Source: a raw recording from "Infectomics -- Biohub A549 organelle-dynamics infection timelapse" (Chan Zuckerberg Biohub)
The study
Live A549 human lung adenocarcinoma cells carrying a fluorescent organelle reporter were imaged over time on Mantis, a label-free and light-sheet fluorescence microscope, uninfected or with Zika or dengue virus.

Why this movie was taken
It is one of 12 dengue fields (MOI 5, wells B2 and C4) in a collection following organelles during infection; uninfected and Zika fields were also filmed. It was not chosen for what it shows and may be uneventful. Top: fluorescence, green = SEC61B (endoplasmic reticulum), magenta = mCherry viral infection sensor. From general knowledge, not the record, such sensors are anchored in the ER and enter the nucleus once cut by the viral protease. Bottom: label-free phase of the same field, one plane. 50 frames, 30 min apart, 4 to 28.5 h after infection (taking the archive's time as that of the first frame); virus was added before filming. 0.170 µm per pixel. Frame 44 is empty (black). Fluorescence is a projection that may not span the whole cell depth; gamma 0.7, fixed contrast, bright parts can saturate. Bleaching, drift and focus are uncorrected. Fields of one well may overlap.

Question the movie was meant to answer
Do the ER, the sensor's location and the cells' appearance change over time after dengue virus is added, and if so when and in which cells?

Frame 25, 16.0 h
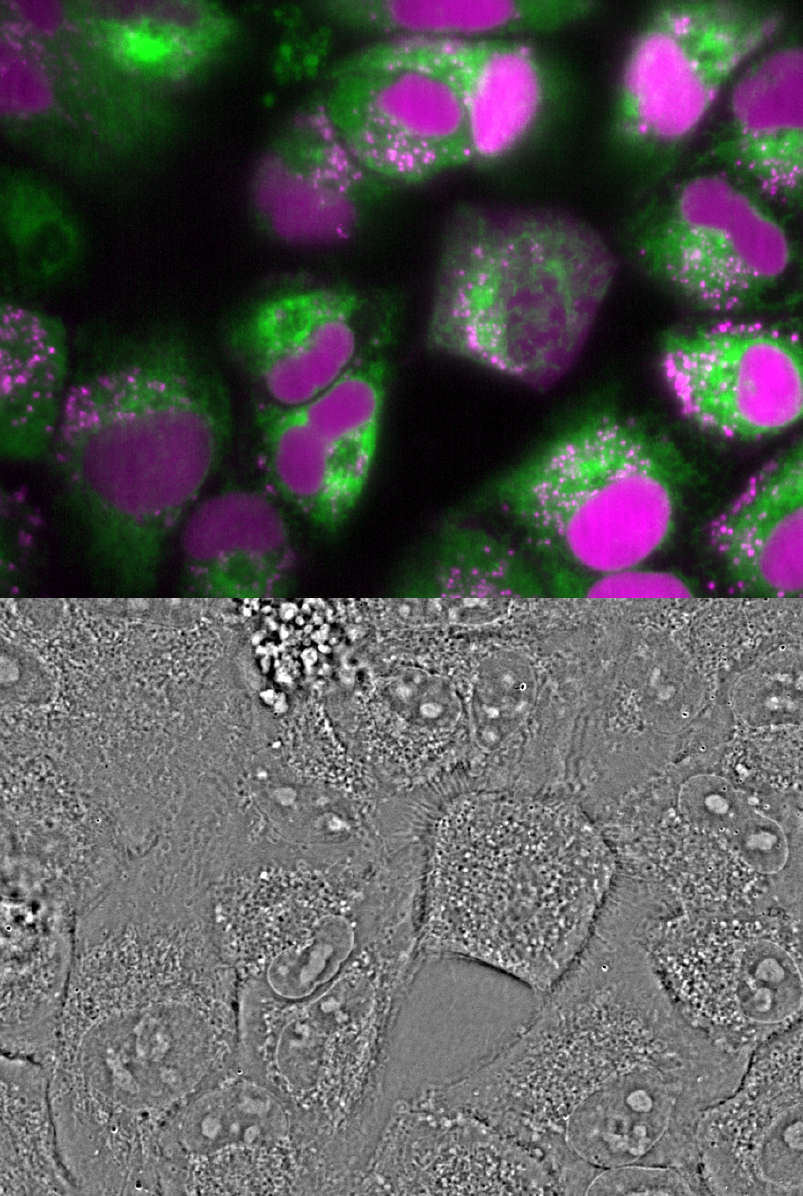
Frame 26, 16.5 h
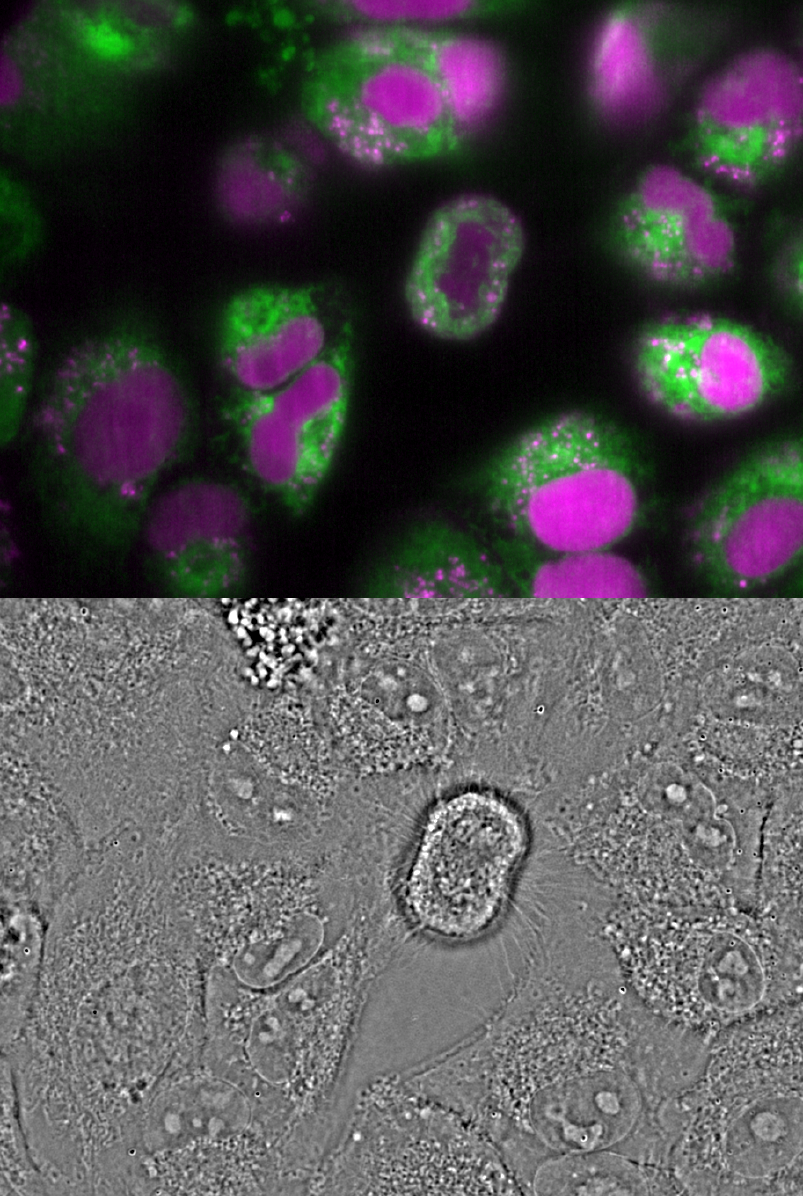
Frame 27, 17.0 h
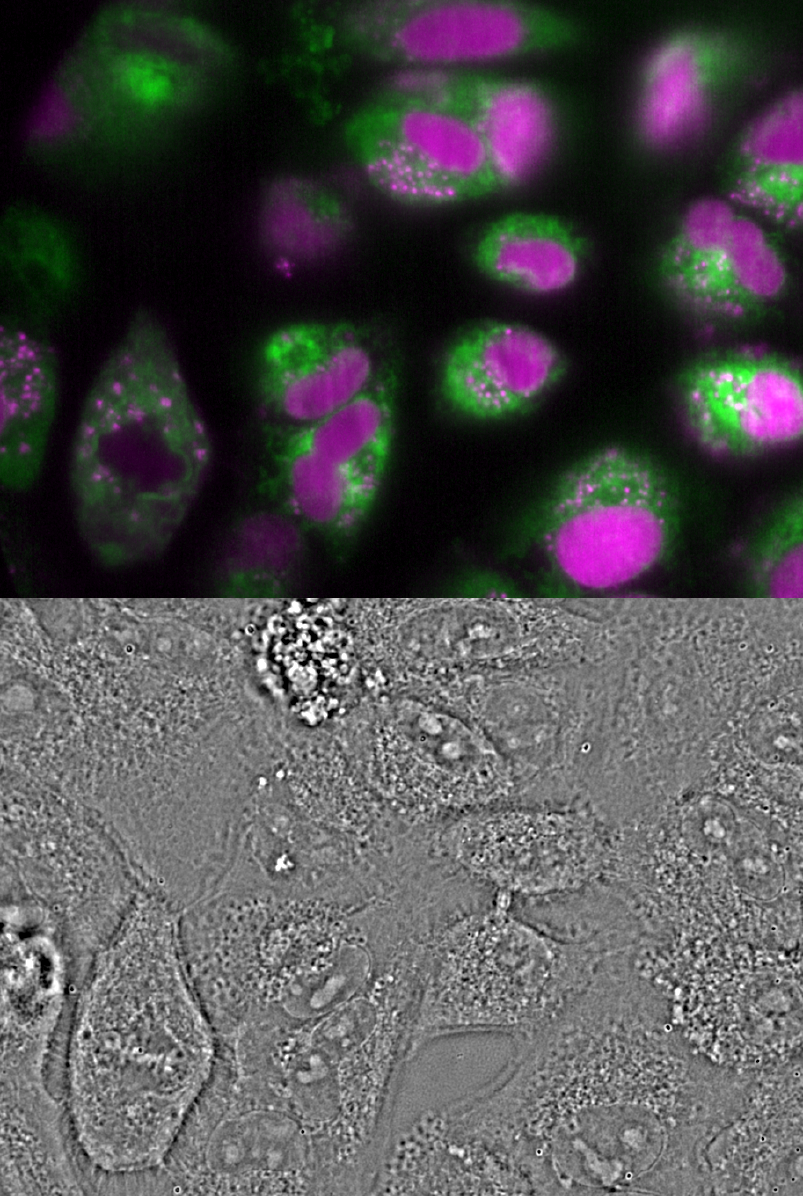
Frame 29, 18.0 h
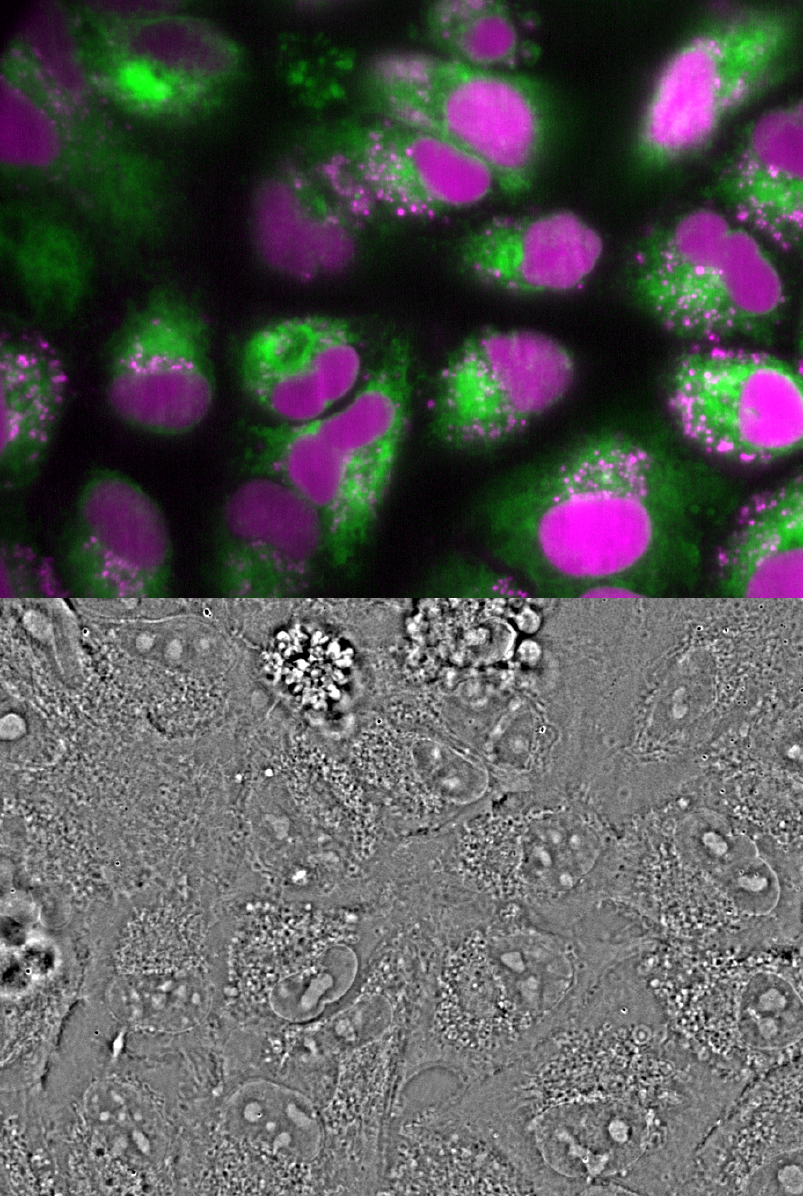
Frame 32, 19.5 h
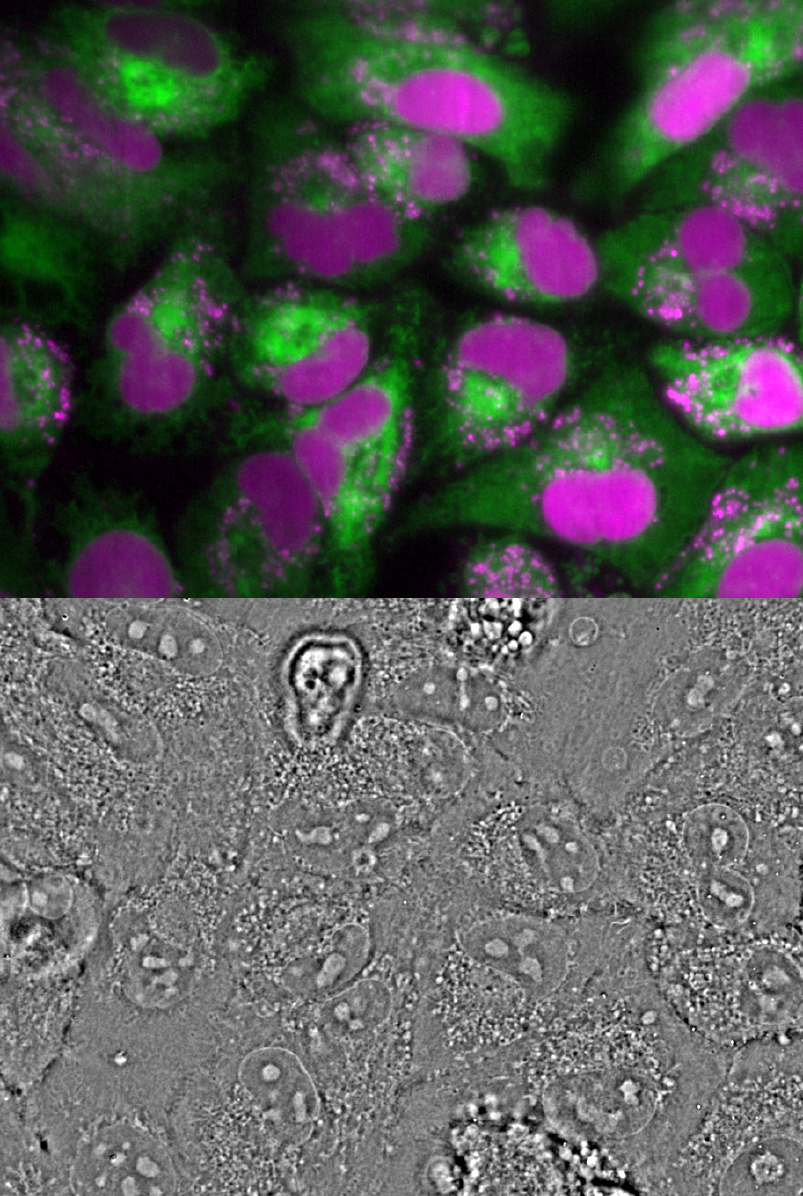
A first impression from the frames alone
Compact juxtanuclear ER, rather than sensor brightness, seems to mark the cells that survive. Seen: most cells with a persistent, tight SEC61B patch against the nucleus are still spread at 28.5 h. Several cells that collapse had spread or weak SEC61B without such a patch beforehand, most clearly the cell across the gap at 18.5-20.5 h. Known: flaviviruses gather ER into perinuclear replication compartments, which would lead one to expect compact cells to be the heavily infected ones. Inference: organised ER gathering may go with tolerance or delayed death, and loss of it may be a late failure step. The notes looked only at sensor level as a predictor of death. The scoring here is post hoc, on few cells, and focus changes SEC61B contrast.

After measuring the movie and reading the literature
ER clumps can disperse in still-intact dengue-exposed cells
In dengue-exposed lung cells the endoplasmic reticulum gathers beside the nucleus, and in six well-followed cells that clump later spread out while the cell still looked intact; three of the six then died and three were alive at the end, so neither having nor losing the clump is shown to decide a cell's fate.

The claim was that compact ER beside the nucleus marks dengue-exposed cells that survive, better than sensor brightness. The tests that would establish it failed or are missing. An objective patch index did not predict fate at three landmarks (AUC 0.62-0.69, p 0.07-0.28), nuclear sensor level scored 0.59-0.60, and blind scoring, cell area and viral staining are absent. Only my unblinded by-eye score at 20 h favours it: 2 of 20 patch cells and 10 of 25 patch-free cells collapsed (p=0.04). The main field alone gives p=0.13, and one reassigned cell moves the pooled value to between 0.01 and 0.18.

The patches themselves are real, but not stable. Of ten candidate losses, six, in three C4 fields, fell clearly more than their neighbours; the others overlap neighbours, which individually fell to about 0.63, or lack sound ones. Three of the six died about 3.5-7.5 h later and three were alive at the end. Of all 11 candidates with a fate, four died, no more than among patch-free cells. The reader's clearest patch-free death had a strong patch at 13.5-15 h and lost it by 17.5 h; the lobed-nucleus survivor and the lower gap daughter lost theirs and lived. One cell that died (T13) and one that lived (T12) regained a patch, and another died from a moderate one. Thus keeping a patch to the end partly restates survival, and losing it is not a death signal.

Could imaging make this? Partly. The projection may miss depth and focus shifts at frames 26-27 and 36-40. Four of the six clear losses straddle a shift; two are in focus and switch within about an hour (field_C_4_000000, 19.0-19.5 h; field_C_4_001000, 19-20 h). A nucleus-free detector first fired mostly at frames 33-35, in a control too. After focus filtering it found 9 losses in 109 dengue patches and 1 in 58 control patches (p=0.17), and it recovered only one of my six cases. Infection specificity is therefore untested in practice. All hand-followed cells are from well C4.

Seen: patches, some losses, individual fates. Inferred: that patches are replication compartments or aggresomes. Untested: mechanism, protection, specificity.

The archive has no paper. Perinuclear ER gathering is known for Zika and dengue (PMC10754076; PMC9640912). The nearest paper, PMC13288479, reports that one-sided aggresome-like clusters in A549 delay death with West Nile and Zika viruses and persist to 72 h. What is left as possibly new is the live loss of such gathering in intact dengue-exposed cells, in six cells.

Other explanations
1. Patch is protective or marks delayed death. For: 2/20 vs 10/25 by eye, p=0.04; precedent in A549 with WNV/ZIKV. Against: objective index not significant at three times; result hinges on one or two uncertain cells. 20%.
2. Geometry: thick compact cells sum more light in projection, re-spreading lowers it. For: cell area and thickness uncontrolled. Against: other5 T12 and other3 T6 change little in outline. 15%.
3. Focus/projection. The projection may miss part of the depth, focus shifts are field-wide, some neighbours fell to 0.63, and automatic hits cluster at frames 33-35 in a control too. It could produce or mistime several losses, and four of the six clear cases straddle shifts. Against for T12 and T6: in-focus frames, neighbours retained. 10% for the whole.
4. Chance/post hoc scoring for the survival link: quite possible, about 40% that no fate association exists (this overlaps the rivals above).
5. Freed soluble fluorophore: nuclei stay dark in focused frames (other3 T6, T8: 0.01-0.03), though 0.05-0.09 in blurred ones. Unlikely.

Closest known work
Nearest: PMC13288479 (opened, passages). WNV/ZIKV in A549 and neural progenitors: replication vesicles and modified ER cluster on one side of the nucleus, aggresome-like; HDAC6 knockdown prevents this and brings CHOP forward; clusters 'delayed activation of the death pathways'. Same: cell line, one-sided ER, delayed death. Differs: other viruses, mainly fixed cells, no per-cell fate in the passages read; clusters persist to 72 h.
PMC10754076 (opened in part): ZIKV and DENV concentrate ER into perinuclear main replication compartments, live imaging 16-28 h; dissolution of the final compartment or fate not in the part read (the word search returned nothing even for words present, so is no evidence).
PMC9640912 (opened, passages): DENV protease/ER reporter, perinuclear ER signal rises over 20-24 h and correlates with the nuclear reporter; no dispersal in passages returned.
PMC10505911 (opened, passages): vimentin/RNF26 hold perinuclear ER under stress, uninfected.
PMC12968617 (abstract only): vimentin cage in DENV/ZIKV.
Left as possibly new: live loss of the gathered ER in intact dengue-exposed cells, seen in six cells.

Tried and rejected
Automatic index as fate predictor: not significant. Patch loss as death predictor: no excess. Field-wide tile patchiness: 75th percentile rises in main (2.7 to 3.6-4.0) and other3 (to 3.8, then 2.7-3.4) but other5 (2.7-3.5) and B2 (2.3-3.3) overlap control other7 (2.6-3.2), so no clean infection contrast. Nucleus-free loss detector: first version double-counted tracks and fired on focus shifts, also in a control; corrected version insensitive and not significant. Neighbour comparison used neighbours chosen as patch keepers, and some tracks are contaminated (other3 T17 switches cell, main T10 index inflated). Mitotic dispersal was set aside by eye because those cells round up.

